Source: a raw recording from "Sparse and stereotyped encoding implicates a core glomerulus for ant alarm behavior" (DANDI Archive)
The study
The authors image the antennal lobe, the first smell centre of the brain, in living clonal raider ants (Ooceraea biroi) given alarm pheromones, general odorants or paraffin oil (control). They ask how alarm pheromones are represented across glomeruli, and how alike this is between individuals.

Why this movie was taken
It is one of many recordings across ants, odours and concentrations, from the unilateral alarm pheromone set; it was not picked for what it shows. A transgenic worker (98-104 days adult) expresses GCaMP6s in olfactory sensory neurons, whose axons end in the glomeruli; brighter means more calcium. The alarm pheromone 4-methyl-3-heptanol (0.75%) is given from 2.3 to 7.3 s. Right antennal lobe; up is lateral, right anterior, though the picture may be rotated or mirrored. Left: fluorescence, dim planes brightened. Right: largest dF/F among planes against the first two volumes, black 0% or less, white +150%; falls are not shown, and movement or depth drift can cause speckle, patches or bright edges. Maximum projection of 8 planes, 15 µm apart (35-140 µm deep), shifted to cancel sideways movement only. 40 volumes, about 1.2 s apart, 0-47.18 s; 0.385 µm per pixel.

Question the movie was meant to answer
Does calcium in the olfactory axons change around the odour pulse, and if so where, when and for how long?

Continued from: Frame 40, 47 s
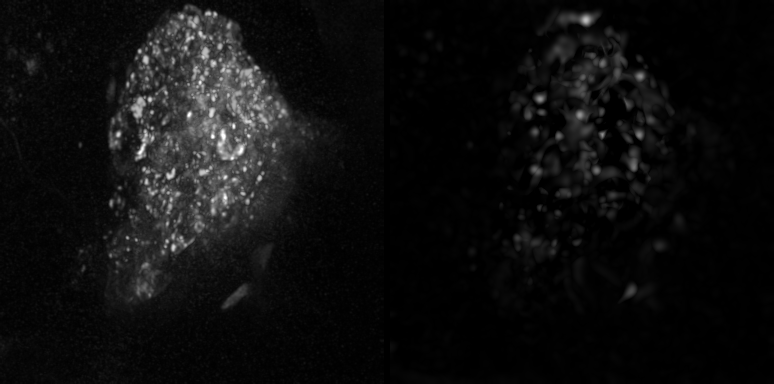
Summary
Olfactory sensory neurons in the antenna send axons into the antennal lobe, where they end in glomeruli. Odour-driven spikes admit calcium into the terminals, which GCaMP6s reports as the lobe's input. At 0 s, resting signal outlined a dense mass of terminals with some rimmed glomeruli. During the pheromone pulse (2.3-7.3 s), no strong, glomerulus-sized rise appeared. One compact medial spot, 3-4 µm across, rose in the volume starting at onset, peaked near +70% at 4 s, was still above +50% at 7 s and faded to about +20% by 12 s.

Later dF/F was mostly widespread and patchy. It alternated volume by volume from 7 to 12 s, spread at 15 s, partly cleared at 21 s, was widest at 25 s, collapsed at 34 s and returned at 35 s. Patches often reappeared in the same places, while resting glomeruli, the brightest terminal cluster and a fibre-like structure outside the lobe changed too. The lobe was therefore probably drifting slowly, moving in depth between recurring positions and deforming unevenly. Slow GCaMP6s decay makes such rapid, lobe-wide calcium swings unlikely.

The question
This movie answers the question only partly. It shows no strong or lobe-wide calcium rise tied to 4-methyl-3-heptanol: at 6 s, nearly 4 s into the pulse, only about 1% of the lobe exceeded +20%. The medial spot is the only site found whose time course follows the pulse, and unlike its neighbours it did not alternate with the movement. It could be calcium entry in a few terminals. Against this, it is small, sites elsewhere in this moving lobe fit equally well to a pulse at the wrong time, and in a 12% trial of the same ant no rise is seen at the matching place during the pulse, although depth may differ between trials. A second 0.75% trial brightens there, but with the whole lobe. In two other workers given 0.75%, the same search finds 10-16 pulse-timed sites, so it can detect such time courses, although those lobes move too. Sparse input is expected: few of the roughly 500 glomeruli responded to alarm pheromones in other ants even at 48% (PMC11265976). A weak or single-glomerulus response could be hidden, and decreases cannot be seen, so this is not evidence that the axons ignore the pheromone.

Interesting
1. The lobe comes closest to baseline at 34 s, partly returns at 44 s, and is displaced again at 35 and 45 s. Gut, muscle or haemolymph pumping could move the brain. I am fairly confident of movement, but not of its source or rhythm: one-volume alternation means the true rate may be too fast for 1.2 s sampling. Faster imaging with a calcium-insensitive marker, alongside video of the mouthparts, antennae and abdomen, would test this.

2. Two compact sites stand out after the odour: one posterior to the centre (up to about +140% at 24 s) and one beside the broad central patch (about +60% or more from 35 to 47 s). Bright signals recur at or near both places in two other recordings of this ant, when its lobe brightens widely, which favours bright terminals carried into the imaged planes over spontaneous calcium. The second site stays lit through several shifts, so local calcium is not excluded. Three-dimensionally corrected imaging without odour, then with sensory spikes blocked, could separate them.

3. Resting signal is very uneven, with bright spots and one especially bright cluster. These could be swollen terminals, clumped indicator or high resting calcium in this roughly 100-day-old worker. The unevenness is clear; its cause is not. Comparing younger workers, using a second marker and staining presynaptic proteins would help.

